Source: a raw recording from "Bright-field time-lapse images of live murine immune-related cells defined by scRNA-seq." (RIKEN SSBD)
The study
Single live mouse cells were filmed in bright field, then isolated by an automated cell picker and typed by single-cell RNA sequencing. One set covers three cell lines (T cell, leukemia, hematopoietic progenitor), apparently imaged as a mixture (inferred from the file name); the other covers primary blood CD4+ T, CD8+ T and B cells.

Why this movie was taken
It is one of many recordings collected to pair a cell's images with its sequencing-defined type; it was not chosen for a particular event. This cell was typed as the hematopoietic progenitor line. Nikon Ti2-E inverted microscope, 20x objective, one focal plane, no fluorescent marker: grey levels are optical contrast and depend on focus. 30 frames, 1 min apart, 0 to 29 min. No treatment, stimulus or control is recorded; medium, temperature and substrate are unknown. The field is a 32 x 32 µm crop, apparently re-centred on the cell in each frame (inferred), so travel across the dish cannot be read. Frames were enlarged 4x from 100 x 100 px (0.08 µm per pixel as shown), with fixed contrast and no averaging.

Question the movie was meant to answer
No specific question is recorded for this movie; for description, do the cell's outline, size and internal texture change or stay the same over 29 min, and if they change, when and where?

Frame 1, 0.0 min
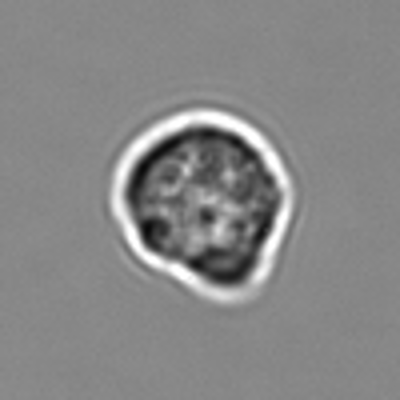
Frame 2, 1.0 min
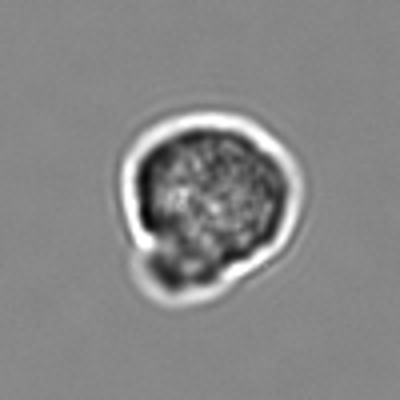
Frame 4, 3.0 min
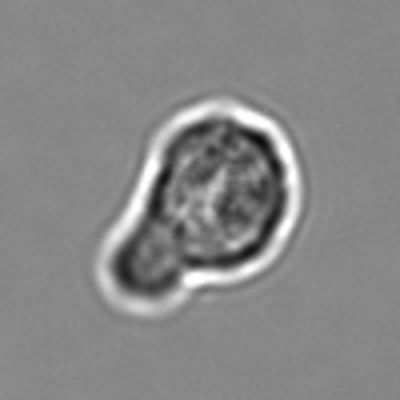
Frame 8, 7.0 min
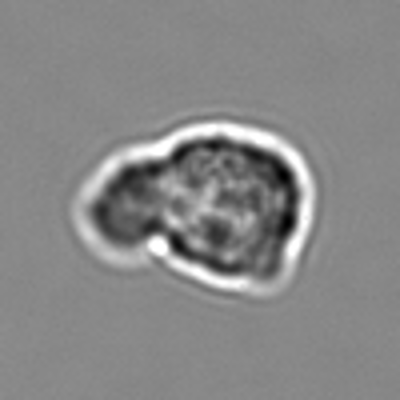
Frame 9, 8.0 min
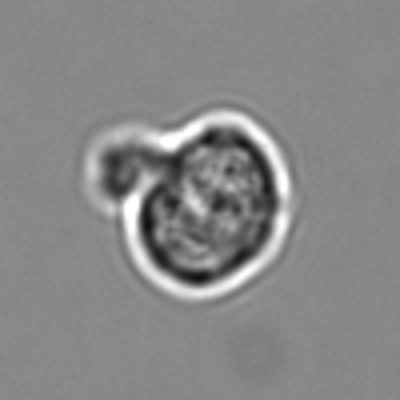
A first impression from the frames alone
The lobe's bearing swings in long one-way runs that reverse, resembling a circus movement or a tethered pivot. Seen: the lobe goes from below the body, past the left side, to the top (0-9 min, with a pause at 3-6 min). It returns through the left to the lower left (about 11-16 min), then sweeps back over the top to the right side (about 16-26 min), and finally turns back toward the top (26-29 min). By eye, successive runs cover roughly 190, 115, 190 and 70 degrees, and most minute steps within a run share one sign. The notes say only that the bearing wanders. The interior texture does not visibly turn with it. Known: in some dissociated embryonic cells, blebs travel around the circumference in so-called circus movements. Inference: the weak or contractile site could travel through the cortex. Alternatively, the lobe or body could be stuck to the dish while the other pivots, or the cell could roll out of plane. Bearings are visual estimates, and a random walk can also produce runs.

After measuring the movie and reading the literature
Blood progenitor's lobe swings round, reverses, and swings back
In one mouse blood-progenitor cell, a single lobe swung about 200 degrees one way round the cell, 110 back, 190 forward and 65 back in 29 minutes; why it swings is not settled.

In one cell of one movie, a single lobe is present in 30 of 30 frames, and its bearing about the body centre moves in four runs: -198, +110, -190 and +66 degrees. The first reader's eye estimates were nearly exact. Successive steps are more alike than in a random walk (lag-1 autocorrelation 0.54, p=0.0004; same sign 75%, p=0.006), but the memory lasts only a minute or two, and neither range nor longest run exceeds chance. It is a persistent walk, not a shown oscillation. Re-centring cannot create it, since angles are taken about the body; enlargement adds no motion; a replacement of the lobe between frames remains possible.

The mechanism is unproven. Three tests were needed. The first asks whether the body turns with the lobe. Interior texture fits the measured lobe step better than other intervals' steps in 8 of 8 settings (p<=0.007; circular shift p=0.034, that test's floor). Yet on the 15 large steps, once shading and elongation are filtered out, rotation no longer clearly beats no rotation (7-9 of 15), and the 21-26 minute run shows none. Partial turning is likely but not secure; it disfavours a circus movement without excluding it.

The second asks whether the tip is held. Fixed background texture lets crop motion be recovered (29 of 29 intervals; 60 of 60 synthetic tests), and the cell moves about 7 um/min. At 5-9 min the body moved 29 um and the tip 5 um; at 26-29 min, 22 and 11 um. In three other windows the tip outran the body. Against nulls given the same choice of window, p is 0.025 or 0.067. Intermittent holding is possible; continuous tethering is not.

The third asks whether motion is crawling or drift. It could not be run: all three moving progenitors go down-right on different plates, and the background pattern may belong to dish or camera.

Only one other movie has a comparable lobe, plate15_39. It swings with weaker persistence (p=0.026, 61% same sign), without detectable texture turning and without a rear bias. The four lobeless movies do not test the claim.

I put a pole-like lobe with partial whole-cell turning and occasional tip holding at about 40%, passive swinging in drift at 27%, circus movement at 18%. The nearest opened paper shows uropods on migrating CD34+ cells (PMC2794375) but follows no bearing. What is left as new is the measured reversing swing in one progenitor. The searches were shallow and no source paper was found. Imaging every 2-5 s with surface beads, a nuclear label and the uncropped field would decide.

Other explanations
1) Passive swing of a weakly settled cell in drifting medium, with the lobe as drag point or rolling contact: about 27%. For: 3 of 3 moving progenitors, on different plates, go down-right; plate14_58 stops abruptly at about 17 min. Against: the main cell first goes up-left for about 4 min; 3 of 6 cells hardly move (0.3-1.0 um/min). A dark spot stayed within about 3 px as the cell passed, but it may be dust on dish or optics, so flow is not excluded.
2) Circus movement (a weak or contractile cortical site travelling round a body that does not turn): about 18%. For: one lobe, gradual angular travel, and no co-rotation at 21-26 min. Against: texture matches the lobe step better than chance; reversals.
3) New blebs arising beside old ones between frames: about 12%. The lobe is present in 30 of 30 frames, but its area varies 6-37 um2 and steps reach 69 deg.
4) Independent-step random walk or segmentation artefact: under 5%.
5) Lobe bearing merely mirrors travel direction: disfavoured. Travel direction is nearly constant after 5 min (R=0.91) while the bearing swings about 190 deg.

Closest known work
Nearest opened: PMC2794375, live CD34+ hematopoietic cells with a uropod that keeps flotillin-2 at its tip during migration. Same: progenitor cells with a rear pole. Differs: its passages read concern protein location; no bearing was followed. Left as new: the measured, reversing swing of a lobe's bearing in one progenitor, with weaker support in a second.
PMC5010735 (opened): zebrafish mesendoderm progenitors alternate runs with blebbing tumbles that reorient them. Differs: in vivo, many transient protrusions.
PMC4328143 (opened; no match for 'circus', 'rotat', 'turning'; abstract): persistent balloon-shaped stable-bleb cells from zebrafish; the abstract reports no lobe swinging round the body.
PMC9337749 (opened): bleb review; the searched words gave no passage on circus movement.
PMC2808253 (not opened, abstract): microtubules and T-cell uropod stability. PMC10651737 (not opened, abstract): upstream leukocyte migration under flow.
Circus movements of dissociated embryonic cells are recalled as established knowledge; three searches returned no paper describing them.

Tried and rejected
Whole-movie tip-lag test: r=0.37, time-shift p=0.21, not established.
Lobe opposite to travel as a general rule: 20 of 21 intervals after 8 min in the main cell, 1 of 8 before; 56% of 25 in plate15_39.
Harmonic-removal control for co-rotation: survives permutation, mostly fails against no rotation on large steps.
Co-rotation in plate15_39: not detected, p=0.26-0.73. No visible positive case there, so uninformative, but it gives no support.
First path solution had one wrong link (15-16 min; its 146 um net is superseded) and failed partly for plate15_39; replaced by consensus over 24 settings. Plate15_39 remains unreliable in its first two intervals and at 26-28 min.
First rotation estimator (global peak): recovered a synthetic rotation within 1.4 deg, but scattered on real frame pairs, including cells that barely move.
Automatic debris detection found nothing. Cross-movie background matching, to tell camera from dish pattern, was not interpretable.
Cannot be run here: flow test with uncropped fields, faster sampling, adhesion or nuclear labels.

